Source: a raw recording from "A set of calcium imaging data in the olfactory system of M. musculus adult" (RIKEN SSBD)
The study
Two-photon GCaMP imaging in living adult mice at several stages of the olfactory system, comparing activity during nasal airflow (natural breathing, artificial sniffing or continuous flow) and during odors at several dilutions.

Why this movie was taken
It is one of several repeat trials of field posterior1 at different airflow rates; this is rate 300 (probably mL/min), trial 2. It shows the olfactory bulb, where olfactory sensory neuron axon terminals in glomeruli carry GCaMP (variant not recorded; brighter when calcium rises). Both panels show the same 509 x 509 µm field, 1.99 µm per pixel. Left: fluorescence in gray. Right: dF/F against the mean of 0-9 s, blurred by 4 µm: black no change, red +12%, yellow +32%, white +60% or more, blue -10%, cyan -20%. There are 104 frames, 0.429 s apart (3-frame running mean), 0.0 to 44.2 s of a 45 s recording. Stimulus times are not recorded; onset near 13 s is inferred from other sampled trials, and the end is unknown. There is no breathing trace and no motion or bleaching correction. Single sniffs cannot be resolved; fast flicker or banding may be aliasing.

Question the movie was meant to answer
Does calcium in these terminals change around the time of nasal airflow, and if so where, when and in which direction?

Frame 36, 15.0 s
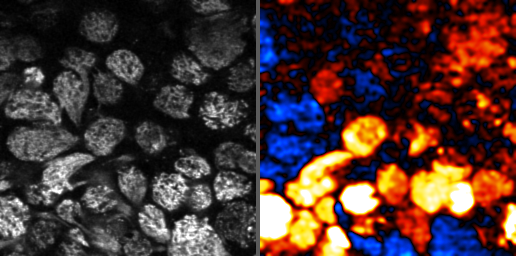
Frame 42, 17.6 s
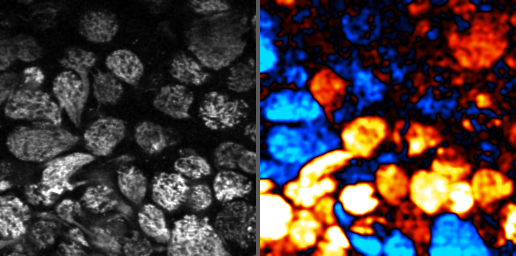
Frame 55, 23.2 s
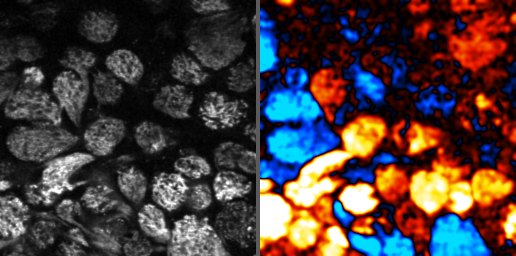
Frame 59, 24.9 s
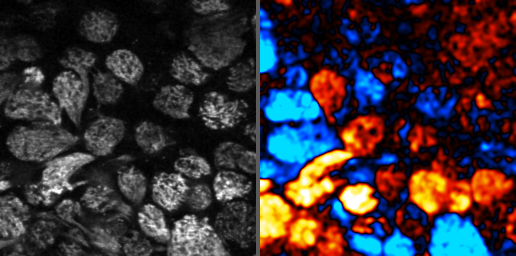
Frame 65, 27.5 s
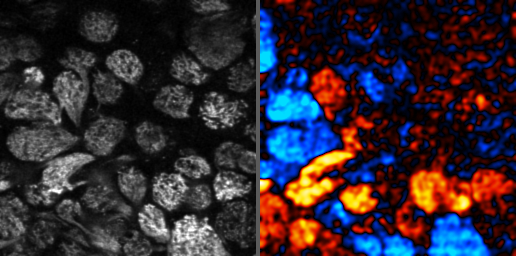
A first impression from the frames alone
A narrow axon bundle is suppressed, which points to less firing in the nose rather than inhibition of terminals. Seen: from 15.0 s a slender, finger-shaped element loses fluorescence while both glomeruli beside it rise, and it reaches about -20% by the late plateau. It recovers slowly and traces remain low to the end. The streaked strand end beyond it falls over the same period. Known: GABAergic presynaptic inhibition acts mainly on terminals inside glomeruli, although dopamine receptors that inhibit release are also reported in the nerve layer. Inference: if this is a fascicle of passing axons, its calcium is falling before the terminals, so its sensory neurons probably fire less during flow. The notes mention the streaked end but not this wedged, continuous element, which helps decide between mechanisms.

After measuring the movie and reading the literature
Small stalked patch dims during nasal airflow
When air flows through a mouse's nose, a tiny comma-shaped patch of smell-nerve fibers wedged between brightening neighbours dims in all six recordings measured of one field, but it cannot be shown to be a passing nerve bundle, and nothing here shows whether the nose or the brain causes the dimming.

The tests the mechanism needs could not be run: a z-stack tracing the element to its target, GABA-B and D2 block, and recording of the matching cell bodies. The one test of order that could be run was inconclusive.

The first reader saw a narrow element dim between two brightening glomeruli, took it for a passing axon bundle, and argued that its sensory neurons fire less in the nose.

The dimming is real: 6 of 6 movies of one field, four at rate 300, one at 200 and one at 50, where it is smaller and gone by 26 s. The element is a bright lobe about 14 x 22 um with a dimmer tail. Late in the plateau of this movie they lose 31% and 34%, against a pre-stimulus scatter of 2%, while the neighbouring head gains 33%. Motion correction leaves the dip almost unchanged. A focus shift is untested but would have to reverse sign between touching structures in every trial. Gamma and blur cannot create it: it is in the raw gray values, and the running mean only smears its timing.

The anatomy does not hold as stated. The bright ridge fades along the tail and is lost in the gap before the streaked end. The strand that can be followed there belongs to the head beside it, and does not clearly dim at rate 300, though it and the head do dip at rate 50. The streaked end is mixed: lower part down 35%, upper rim up 65%. Lobe and tail resemble the lower streaked end in time (r 0.91-0.96), but two remote suppressed regions match as well (0.95-0.98), so the likeness shows no connection.

On order, one result favours the reader. The tail reaches half-dip before the whole lobe in 5 of 5 trials, by 0.46 s on average. With the lobe core it does so in 3 of 5, against the lower streaked end 2 of 5, and against a large suppressed glomerulus 3 of 5. Correcting for assumed spill restores 5 of 5 but depends on the assumption. Frames are 0.43 s apart and averaged over three, so order stays unresolved.

The best account is one small member of a suppressed group: 14 regions of this field dim and 21 brighten. Whether it is terminals, stalk or both is inferred. The nearest opened paper, PMC6597857, found inhalation-linked suppression in 3 of 72 glomeruli; PMC7335155 names presynaptic inhibition as an alternative for suppression. What is left as new is one more example, from one field. The probable source, Iwata et al. 2017, could not be opened, and linking this file to it is inference.

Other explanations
1. Passing axon fascicle with reduced firing in the nose (first reader), about 18%. For: tapered tail pointing to the streaked end, dipping as deeply as the lobe and ahead of the whole lobe in 5 of 5 trials. Against: no visible strand in the gap; lead falls to 3 of 5 with the lobe core; remote regions share the trace. Even an early axon dip would not exclude receptors in the nerve layer.
2. Presynaptic GABA-B/D2 inhibition, about 30% as cause. For: half-dip about 2 s after neighbours' half rise. Against: slow calcium and indicator decay would give the same lag; PMC7335155 states GABA-B suppression is largely intraglomerular. No drug test exists here.
3. Motion or focus, about 3%. In-plane motion corrected, dip stays. A z shift is untestable without a z-stack, and would have to repeat and recover each trial.
4. Vessel edge or hemodynamic shading, about 3%. No reference dye channel, so untested; depth and the bright lobe argue against it.
5. Airflow washing away ambient odor: a form of less firing; untestable here.

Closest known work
Nearest opened: PMC6597857. GCaMP6f in OSN terminals; inhalation-linked suppression in 3 of 72 glomeruli (whether in clean air or odor is not clear from the passage). Same: suppressed OSN input. Differs: single artificial inhalations; no axon-bundle claim in the passages read. Left as new: only one more suppressed element, under sustained flow.
PMC7335155 (opened): inhibitory responses more easily detected in glomeruli than in OSN cell bodies; GABA-B/D2 named as an alternative for mixture suppression. Odors, not airflow.
PMC13116878 (opened): tonic glomerular activity partly driven by airflow and OSN spiking, permitting graded decreases. Mixed labelling, awake mice.
PMC13223235 (opened): states tonic presynaptic GABA-B action on OSN terminals. Fear learning.
PMC11021479, PMC8270923, PMC9354957: opened; passages read show no OSN axon suppression by airflow.
Inagaki et al. 2020 (Cell Rep, widespread inhibition in OSNs): seen only as a citation. PMC7443284 and PMC8260259: not in the open collection.

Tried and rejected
Consistent lead of tail over terminals: 5 of 5 with the whole lobe, 3 of 5 with its core, and spill correction shifts everything, so it is unresolved, not absent. My first report said no lead was found; that was too strong. Trace similarity as proof of connection: rejected, remote regions match equally. Following the element by cross-sections: ridge lost in the gap. Motion and defocus: simulated and corrected, too small. Processing: the 3-frame mean and 0.43 s frames blur onset order; fixed ROIs on an axial slice cannot separate axon from neuropil; the detector offset is unknown, so percentages are approximate.

